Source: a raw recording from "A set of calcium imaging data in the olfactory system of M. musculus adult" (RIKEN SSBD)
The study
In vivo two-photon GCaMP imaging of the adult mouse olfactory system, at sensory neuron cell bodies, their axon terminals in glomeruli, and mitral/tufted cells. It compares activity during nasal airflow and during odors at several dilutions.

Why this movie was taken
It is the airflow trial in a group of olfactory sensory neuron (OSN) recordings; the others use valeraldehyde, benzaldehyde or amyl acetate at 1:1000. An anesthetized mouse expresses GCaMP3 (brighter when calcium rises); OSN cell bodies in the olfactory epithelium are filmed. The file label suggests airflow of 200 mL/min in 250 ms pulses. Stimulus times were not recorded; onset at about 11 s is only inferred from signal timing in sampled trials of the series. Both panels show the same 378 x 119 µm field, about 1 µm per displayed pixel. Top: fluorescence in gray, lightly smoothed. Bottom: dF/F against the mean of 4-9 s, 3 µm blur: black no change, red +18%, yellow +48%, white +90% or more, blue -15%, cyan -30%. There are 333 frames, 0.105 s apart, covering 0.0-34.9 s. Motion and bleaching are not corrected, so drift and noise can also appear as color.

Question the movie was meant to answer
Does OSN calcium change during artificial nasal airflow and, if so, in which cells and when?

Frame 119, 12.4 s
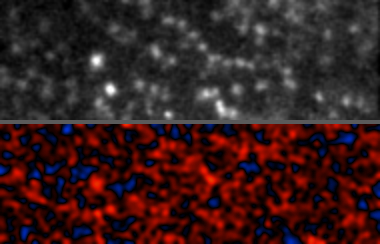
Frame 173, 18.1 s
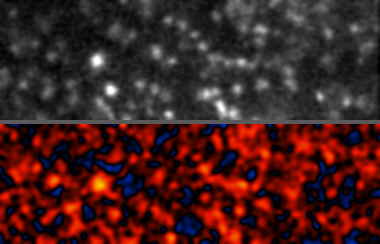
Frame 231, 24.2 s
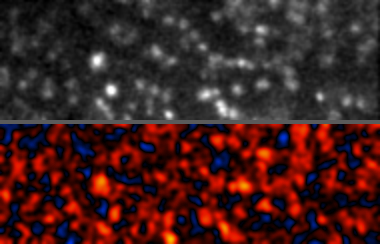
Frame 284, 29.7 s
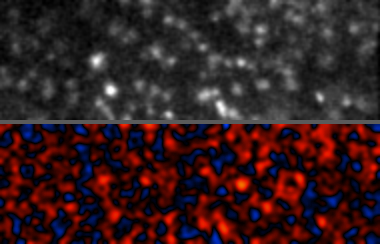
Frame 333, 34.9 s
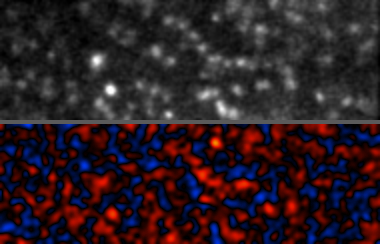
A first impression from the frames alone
The broad slow rise has few or no opposite-going cells and could partly be a pH or cooling effect on GCaMP3. From 11.9 s to about 20 s almost the whole dF/F map turns positive, and it fades slowly after the pulses. The notes count 54 of 65 sampled somata above +10%, none clearly dimming, with about +5-6% between cells. Established knowledge: GCaMP-type fluorophores brighten when pH rises, and fluorescence also depends on temperature. Inference not considered in the notes: airflow could flush CO2 from the nasal cavity or cool and dry the mucus, changing pH, temperature or osmolarity across the epithelium over seconds and reversing slowly. That would give a broad, same-sign, slowly integrating signal without spikes. The unequal cell gains (about +39% down to near background) argue that calcium also contributes, so the proposal is mainly for the common part.

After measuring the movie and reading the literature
Puffed air brightens nearly every smell neuron
During about ten seconds of air puffs, 51 of 52 measured smell neurons in one recording slowly brightened by about a quarter, including 24 of 25 that barely reacted to three odors, but the cause (calcium, acidity, temperature or optics) is untested.

The decisive controls are absent: one airflow trial in one animal, no calcium-insensitive reporter, no pH, temperature or blood measurement, no stimulus trace, and unknown carrier flow in the odor trials. What follows is a confirmed observation with an untested cause.

Air was puffed through the nose of an anesthetized mouse while olfactory sensory neuron (OSN) cell bodies were filmed. The first reader reported a broad, slow brightening and proposed that part of it is a pH or cooling effect on GCaMP3.

The brightening is there. Field brightness pulses at 2 Hz during the stimulus. Measured against its own surround, which cancels the unknown detector offset, 51 of 52 somata rose by more than 10%, median 26%, and none clearly dimmed. Sham baseline windows scatter by 3%. Display gamma shifts the median between 22 and 33%, but 49-51 of 52 still exceed 10%.

In the three odor movies of the same field, the same cells have medians of 0.5-4%, and only 17, 13 and 7 of 52 exceed 10%. Of 25 cells that barely responded to any odor, 24 rose in airflow. So airflow adds something shared by nearly all measured cells, in the somata themselves and not mainly between them as first written.

It is not one signal. Tissue far from somata jumps at the first puff and has lost two thirds of its rise by 26-29 s, while somata keep two thirds, odor-silent cells included. Soma gains differ by five times the noise. The first flash comes with movement and soma changes of both signs, so it is probably largely mechanical. The slow part is not defocus: the average soma profile is unchanged.

I lean only weakly to calcium (about 45%). OSN mechanosensitivity is established, and PMC13116878, the nearest paper opened, cites airflow responses in about 50% of glomeruli. Two results speak against a purely receptor-specific calcium response: 51 of 52 is far above half, and odor-silent cells spread little more than noise (0.043 against 0.034), as a shared pedestal would give. GCaMP probes are pH sensitive and nasal CO2 varies with breathing, though cultured human nasal cells did not alkalinize when CO2 was removed. An optical gain is equally possible, because a slow sideways shift accompanies the rise. I give pH or temperature and optics about 22% each.

The source paper, inferred to be Iwata and colleagues 2017, was not readable; its Figure 1C probably shows this trial. What remains as new is the near-universal soma gain in this one field.

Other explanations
1. pH or temperature effect on GCaMP3 as main cause of the shared soma rise (about 22%; some contribution, about 40%). For: sign, breadth, slowness, and the tight gains of odor-silent cells; GCaMP probes are pH sensitive near physiological pH; nasal surface CO2 varies about 0.04-1% with breathing. Against: one uniform gain fails (whole-sample chi-square per cell 22.7; one cell near zero; between-cell tissue has another time course). CO2 removal lowered or did not raise pH in cultured human nasal cells. Untested here.
2. Optical or hemodynamic gain: less blood absorption, changed mucus, surface pushed (about 22%). For: x displacement builds to about -0.5 px and partly recedes on a similar timescale; slow rise nearly proportional to pixel brightness (slope 0.25, zero near the darkest gray); tight odor-silent gains. Against: soma and between-cell decays differ, cell gains differ. Untested.
3. Focus shift as cause of signal 3 (about 5%). Against: mean soma profile unchanged to about 0.003 of peak and 0 of 52 cells clearly dim. Likely for the first puff, where signs are mixed.
4. Out-of-focus spill: may explain part of the between-cell rise, not soma-minus-ring gain.
5. Odor contamination of the air (about 5%): expected to be selective like the odor trials; correlations with odor gains are weak though one is nominally significant (rho 0.32, p 0.02 for valeraldehyde; 0.10; 0.25).
6. Bleaching, saturation, repeated frames: no duplicates, saturated pixels below 0.03%.

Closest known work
Nearest: PMC13116878 (opened) states that OSN axons respond to airflow in about 50% of glomeruli, with amplitude varying by glomerulus, citing Carey 2009 and Iwata 2017. Same: airflow excites OSNs unevenly. Different, and what is left as new: somata, 51 of 52 rising, and a tight +25% in cells silent to three odors.
PMC7378796 (opened): OSN signals lock to sniffing without odor; axons and rhythm, not a slow shared soma rise.
PMC9354957 (opened): two-photon imaging of OMP-GCaMP3 OSN somata; odor under constant airflow; no airflow-alone result in passages read.
PMC7335155 (opened): OSN somata and glomeruli under constant 100 mL/min airflow with no-odor blanks; no puffed-air test in passages read.
PMC8660884 (opened): GCaMP pH sensitivity near physiological pH; the artefact mechanism, not OSNs.
PMC11354224 (opened): nasal surface CO2 and pH in cultured human ciliated cells; no GCaMP.
PMC3465963 (opened): GCaMP3 in cortical slices; no pH result in passages read.

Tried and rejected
Displayed dF/F at face value: rejected, because the undivided offset compresses dim areas. The soma-minus-ring ratio used instead finds both silent cells and large responders in the odor movies, so it can return zero.
Could processing have made it? The gain size depends on undoing the display gamma: medians are 22% without inversion (49 of 52 above +10%) and 33% with over-correction (51 of 52); rebuilt from the color panel (using an offset fitted to the gray panel, so not fully independent) the median is 23% (51 of 52). So the size is uncertain by several points, the near-universal sign is not. The record describes only smoothing and fixed contrast, no frame averaging or projection; smoothing mixes soma and ring and cannot create a time course.
One uniform gain for everything: rejected by checks. For odor-silent cells alone it is only weakly rejected (chi-square per cell 7.4 including one outlier near zero).
Additive light leak alone: rejected, slow change scales with brightness. Focus drift for the slow part: rejected.
Cell-by-cell decay differences (late/slow even-odd r 0.81): not relied on, since the slow-decay group dips at the first puff. The few dimming cells in odor movies may reflect bright neighbors in rings; not claimed as inhibition. A search for GCaMP3 pKa was refused.

